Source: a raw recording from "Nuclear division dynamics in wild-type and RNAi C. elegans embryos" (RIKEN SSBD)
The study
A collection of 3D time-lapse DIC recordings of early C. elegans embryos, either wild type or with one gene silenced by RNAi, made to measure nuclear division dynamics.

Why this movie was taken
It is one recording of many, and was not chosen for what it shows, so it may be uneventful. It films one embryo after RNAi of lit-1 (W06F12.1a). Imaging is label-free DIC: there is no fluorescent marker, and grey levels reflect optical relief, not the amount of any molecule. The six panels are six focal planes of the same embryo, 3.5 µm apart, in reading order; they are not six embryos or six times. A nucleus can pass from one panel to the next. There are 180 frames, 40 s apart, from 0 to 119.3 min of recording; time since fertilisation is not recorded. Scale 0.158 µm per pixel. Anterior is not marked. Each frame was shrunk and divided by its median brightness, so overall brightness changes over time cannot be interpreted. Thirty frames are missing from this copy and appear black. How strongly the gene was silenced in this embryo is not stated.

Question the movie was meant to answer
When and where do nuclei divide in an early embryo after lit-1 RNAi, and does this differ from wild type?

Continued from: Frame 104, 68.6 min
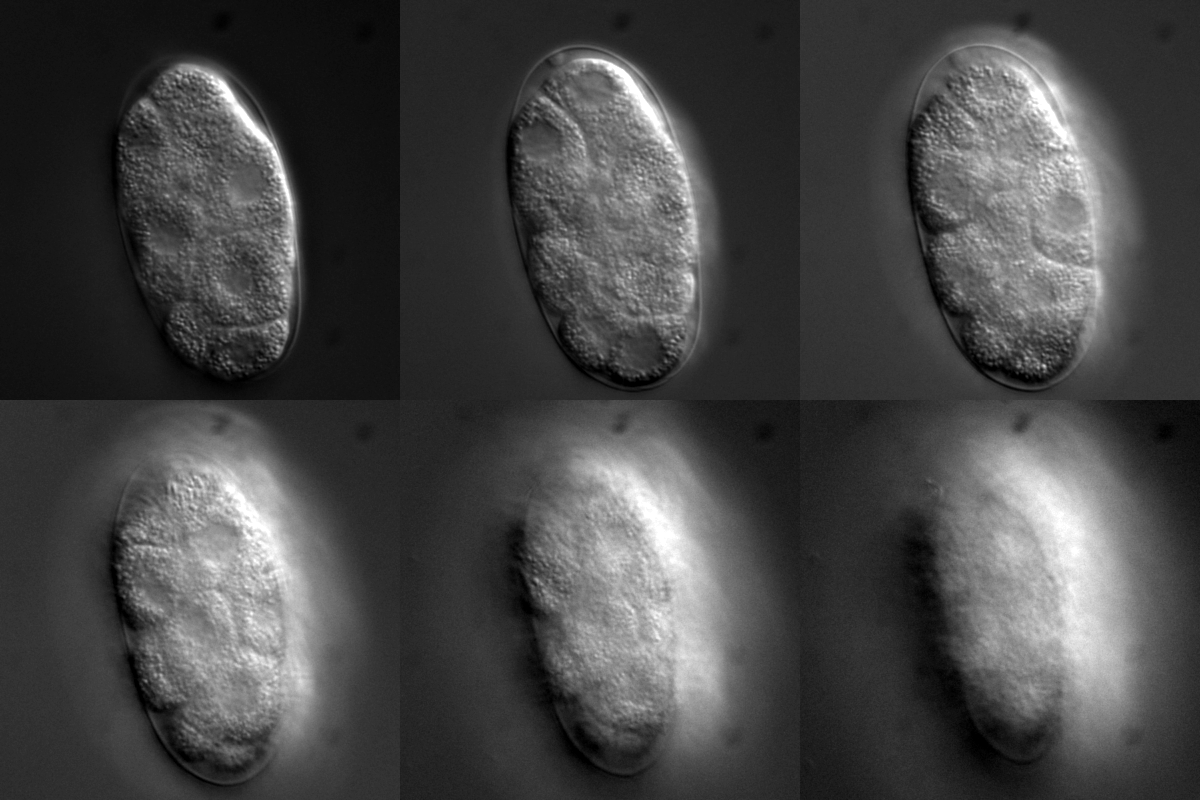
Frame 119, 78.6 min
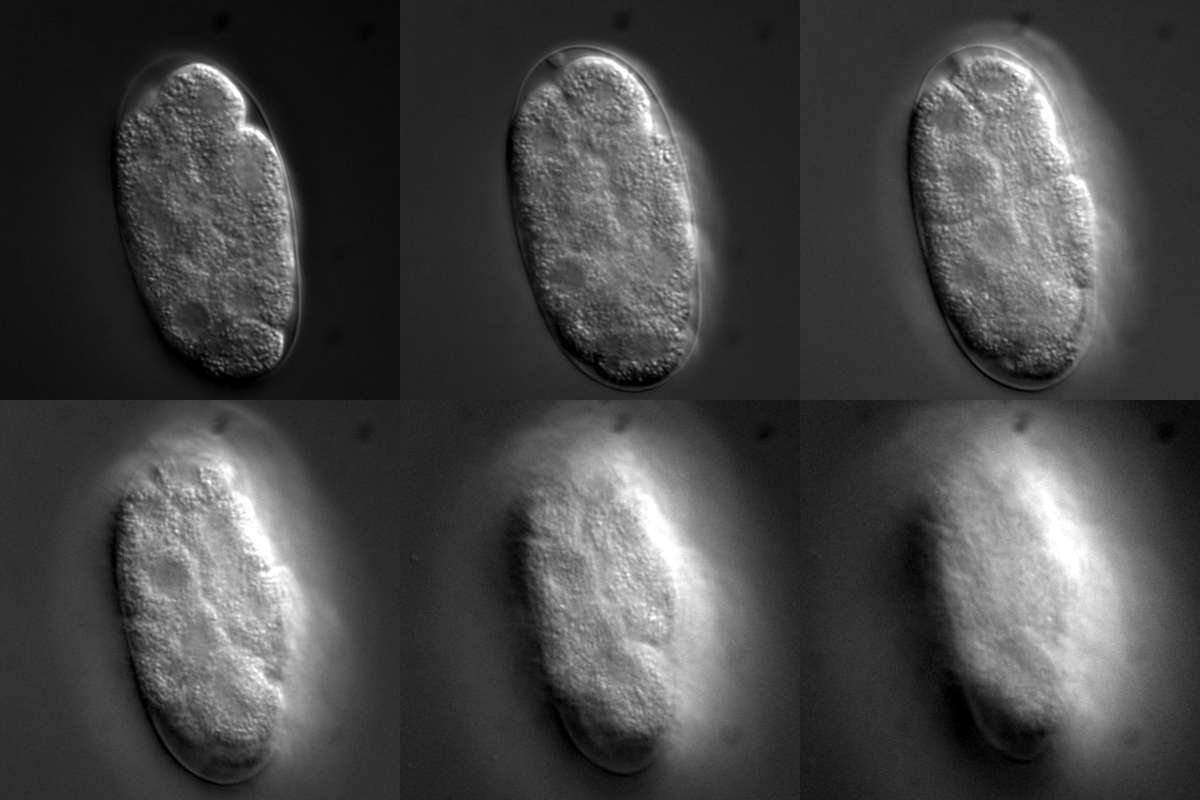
The AB lineage has spent this interval in interphase and now enters its next mitosis nearly in unison. AB descendants along the anterior and both flanks enlarge crisp nuclei until about 75.3 min; many blur at 77.3 and are lost by 78.6, consistent with envelope breakdown. Successive AB mitoses have thus begun roughly 15, 17 and 19 min apart, the gradual slowing expected as cells get smaller.

An anterior cell rounds away from its flank neighbour. Their cleft begins while both nuclei are intact and deepens by 78.6 min, so mitotic cortical tension is probably opening an existing boundary rather than cutting a new one.

The posterior founders divide in their own order. E has completed cytokinesis by 70.0 min, leaving the presumed Ep beside P3 and Ea in front of it, each with a new nucleus. The presumed C nucleus, distinct at 70.0–70.7 min, is lost at 71.3, and a boundary between its daughters appears by about 74 min. The P3 nucleus blurs after 75.3 min and is lost by 78.6, so P3 enters mitosis with the AB cells, later than C, as in wild type.

Both presumed E daughters and two inner nuclei, probably the MS daughters, persist. Only about 11 min have passed since E's breakdown, too few to judge LIT-1.

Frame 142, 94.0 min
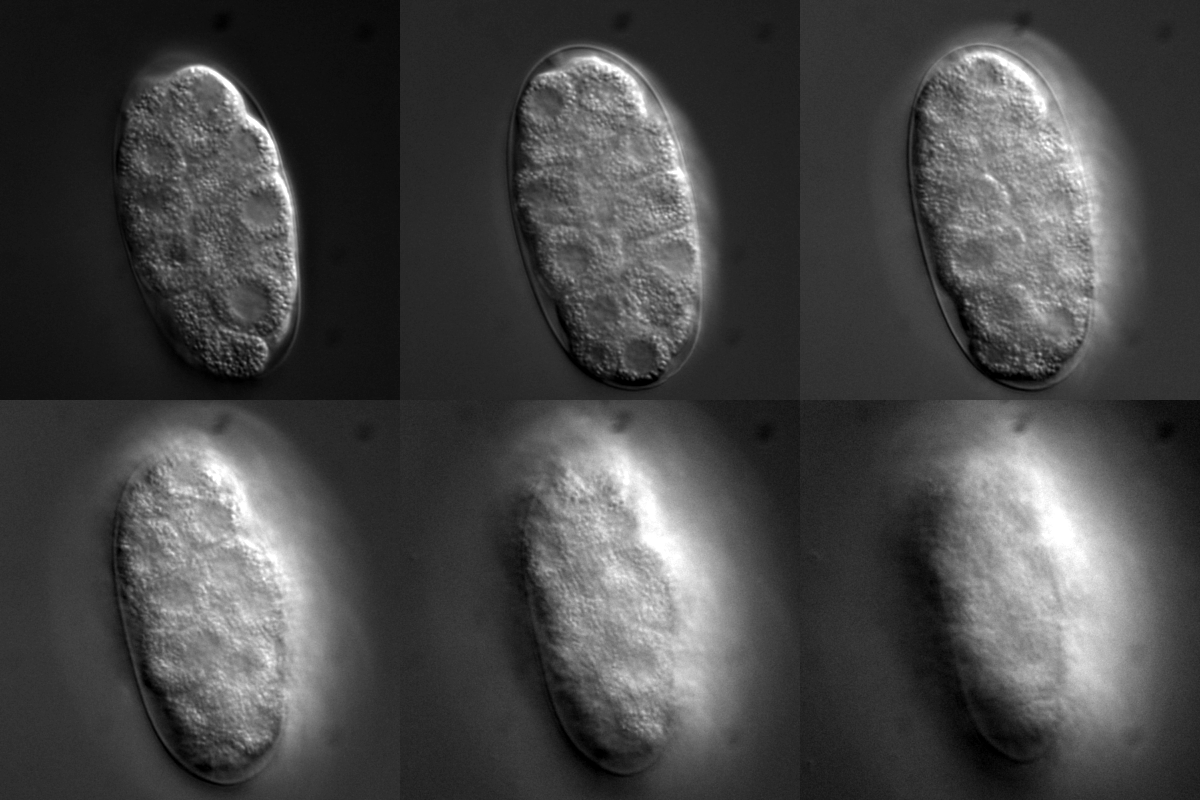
The AB descendants have left mitosis and are spending a long interphase regrowing nuclei, probably as 16 cells now. Pale nuclei return by 81–84 min and are crisp in many outer cells by 94.0 min, with no clear synchronous breakdown, and the anterior cleft has flattened as mitotic tension presumably fell.

P3 has divided: by 80.0 min a deep cleft separates two granular cells side by side at the posterior pole, presumably P4 and D, and each has its own nucleus by about 85 min.

The MS and E lines now part. Two inner nuclei, probably MSa and MSp, stretch at 87–88 min and are lost by 90 min, about 24 min after MS broke down. The two presumed E daughters, followed since their birth, keep their nuclei throughout. At 94.0 min, 27 min after E's breakdown, Ep's edge softens for a few frames, but no spindle or furrow appears. E daughters turned into MS-like cells would have divided with MSa and MSp, so this argues against strong LIT-1 loss here.

Ep's outline in the shallowest plane narrows from roughly 9 to 5 µm between about 82 and 90 min, and granular neighbours cover it by 92–94 min as a gap opens beside it. This fits ingression; in wild type endoderm precursors internalize by apical constriction from the 26-cell stage [PMC10081768].

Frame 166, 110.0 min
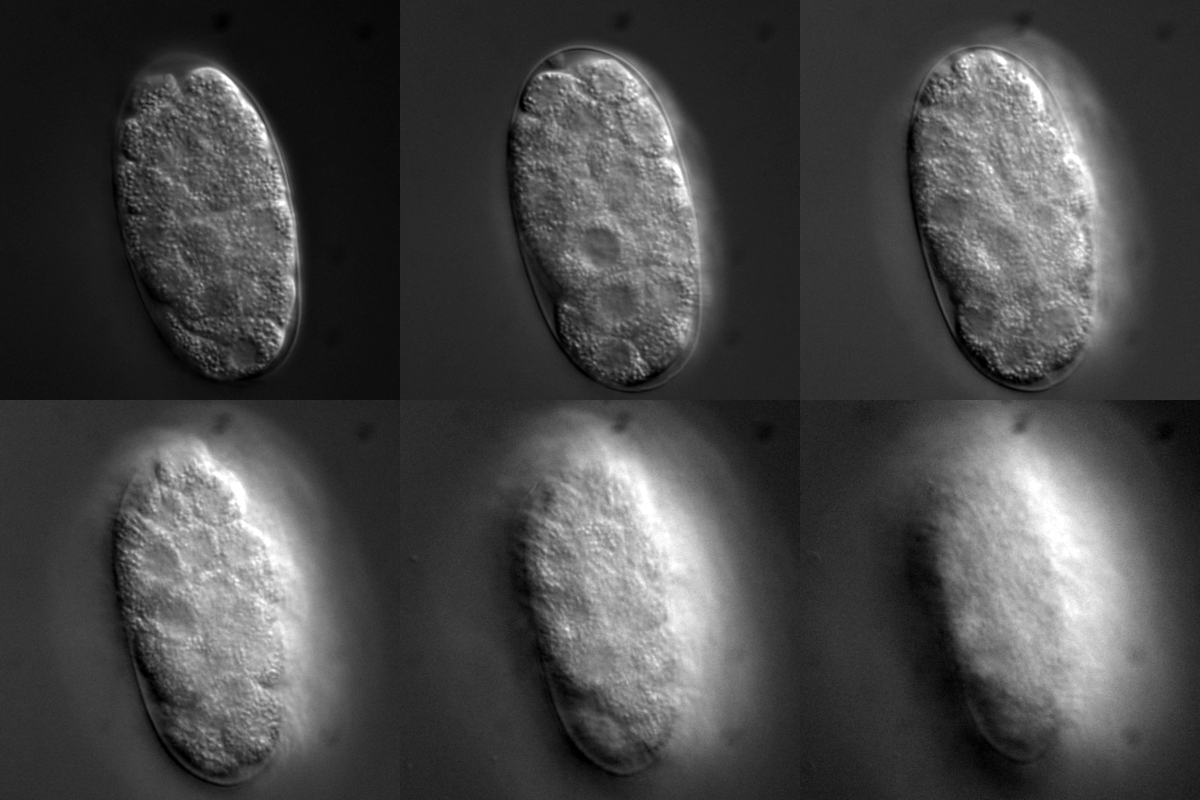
The AB descendants have ended their long interphase and gone through another broadly synchronous mitosis, so AB is probably passing from 16 to 32 cells. Outer nuclei stay crisp until 102.0 min, and most are lost by 107.3, consistent with envelope breakdown between those times. By 110.0 min the anterior surface is cut by fresh notches into small rounded lobes, probably new furrows, though daughters cannot be counted. The AB cycle has lengthened again, from about 19 to about 25–28 min, close to the 28 min reported for wild type [PMC4152275].

The two presumed E daughters, one behind the other, keep large round nuclei through 110.0 min while AB divides around them. They have now been in interphase for about 40 min, nearly twice the MS daughters' cycle. This is the long endodermal cycle, which in other work depends on the P2 signal raising the mitotic inhibitor WEE-1.1 in E and is weakened in a lit-1 mutant [PMC4152275]. Its presence here argues against strong lit-1 loss. The front nucleus passes close to probable MS descendants before 100 min, so its identity is less secure than the rear one's.

A granular posterior-pole cell, probably P4 or D, also keeps its nucleus. The gap beside the E daughters persists as a notch, consistent with their having sunk inward.

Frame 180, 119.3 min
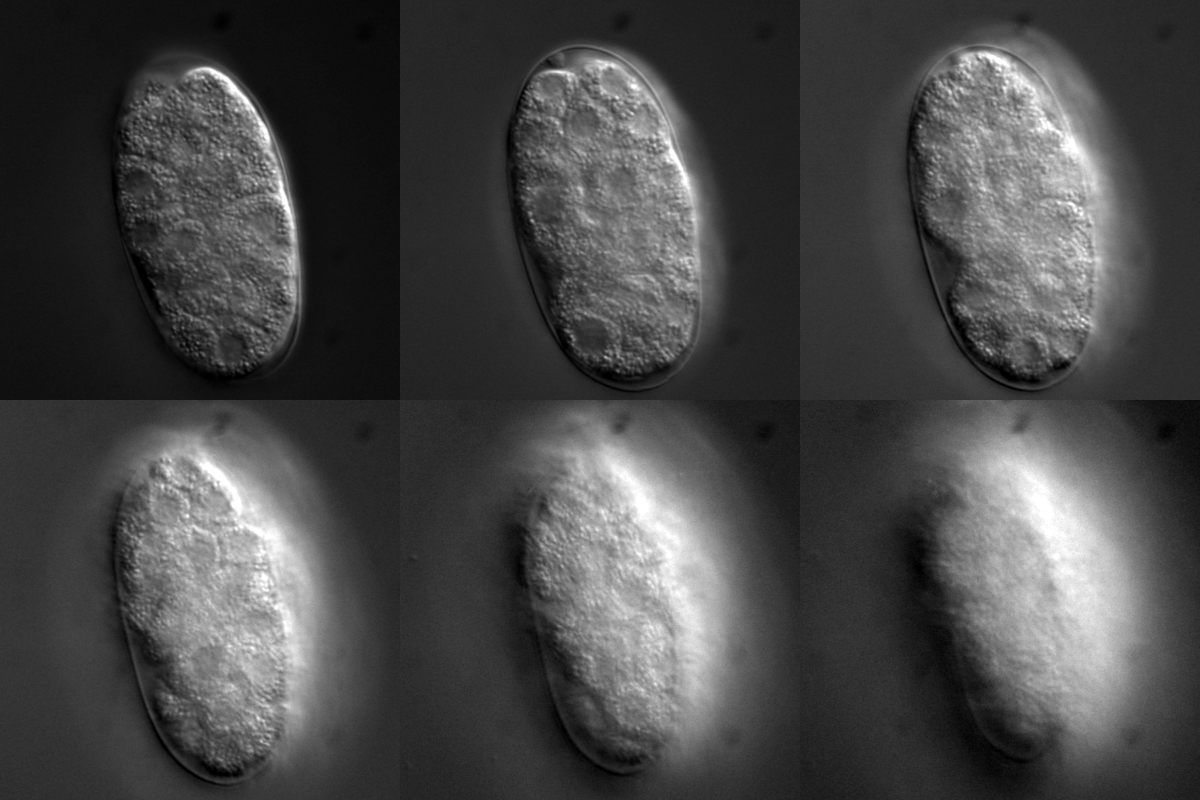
The AB descendants have left mitosis and are rebuilding nuclei as the two presumed E daughters at last take their turn to divide. Round nuclei reappear in anterior cells by 111–113 min and are crisp in many outer cells by 119.3, supporting completion of the AB round, though all 32 cells cannot be counted.

Both E-daughter nuclei stay distinct to about 115 min. The front one, Ea, spreads into a transverse clear band by 116.7 and is lost by 118.0; the rear one, Ep, spreads at 118.0 and is lost by 119.3. This is consistent with envelope breakdown and forming spindles, but no furrow is seen before recording ends. Mitosis thus comes about 50 min after E's, against about 24 min for the MS daughters. The cycle is not shortened as lit-1 loss predicts; it is even longer than the 40–42 min reported for wild type [PMC4152275]. The ordered, sister-like timing supports the lineage, though an MS descendant could have been mistaken for Ea.

A granular posterior-pole cell, probably P4 or D, retains its nucleus. The flank gap deepens into a cleft beside the E daughters, probably through gastrulation movements. The recording ends without a visible lit-1 effect in the lineage where it was most expected.

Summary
The early embryo uses PAR polarity, dynein-driven spindle positioning and lineage-specific cell-cycle timers to turn one zygote into ordered founder cells. Here the zygote ruffled and relaxed a pseudocleavage furrow (0 to about 7 min). Its pronuclei met by 8.0 min, and it divided unequally into AB and P1 by 16.0 min. AB entered mitosis at about 25–26 min and P1 about two minutes later. AB's spindle skewed within the shell, and P1's unequal division completed a four-cell rhomboid by about 34 min. The AB pair entered mitosis together at about 41–43 min, followed by EMS (cleaving by 48.7) and P2 (cleaved by 51.3).

AB descendants kept dividing in near-synchronous waves, with envelope breakdown near 58–59, 77–79 and 102–107 min. MS (64.6–66 min) and E (66.7–67.3 min) followed the first of these, then the presumed C (71.3 min) and P3 (lost by 78.6, cleaved by 80.0). The presumed MS daughters entered mitosis at about 88–90 min, while the presumed E daughters kept their nuclei until about 117–119 min. The rear E daughter was apparently covered by neighbours by 92–94 min.

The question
The movie answers this for the main lineages. The 16.0, 28.0–34.7, 43.3–48.7 and 51.3–53.3 min frames show AB before P1, then the AB pair, EMS and P2, with two unequal posterior cuts. Individual AB cells cannot all be followed, but E and its two daughters can.

The strongest lit-1 test, early division of E's daughters, gives no sign of LIT-1 loss. They divided about 50 min after E, whereas MS's daughters took about 24 min. In other work the wild-type values are 40–42 and 22–24 min, and lit-1 mutants lower the WEE-1.1 reporter that marks the mechanism for this delay [PMC4152275]. In one wild-type recording of the same collection they were about 37–39 and 21 min. No departure from wild-type order was seen. Silencing may have been weak in this embryo. The front E daughter's identity is the less certain, and one embryo cannot speak for the gene.

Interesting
1. The E daughters' cycle was longer, not shorter, than in wild type: they followed the MS daughters by about 28 min, against about 19 min in other work [PMC4152275] and in one wild-type recording here. The MS and late AB cycles were near published lengths, so general slowing explains it poorly. Variable WEE-1.1 levels, growth conditions or a tracking error could. I am fairly confident of the rear daughter's timing, less of the cause. More lit-1 RNAi embryos with a histone marker and an end-3 or wee-1.1 reporter would test it.

2. ABa abruptly withdrew from part of the anterior shell between 42.7 and 43.3 min as the AB pair divided. This could be the chiral cortical flow that skews ABa and ABp and breaks left–right symmetry in wild type [PMC7394549]. The movement is clear, the cause uncertain: spindle elongation in a tight shell could suffice. Imaging myosin and spindles, with formin CYK-1 reduced or the shell removed, would separate these.

3. The rear E daughter's outline in the shallowest plane shrank from about 82 min, neighbours covered it by 92–94 min, and a gap beside it became a deep cleft by 119.3 min. This is what ingression by apical constriction would look like, and embryos that fail to make endoderm generally do not start it [PMC4152275]. My confidence is moderate, because surfaces are blurred in depth. A membrane marker with an end-1 or end-3 reporter, compared with wild type, would settle it.

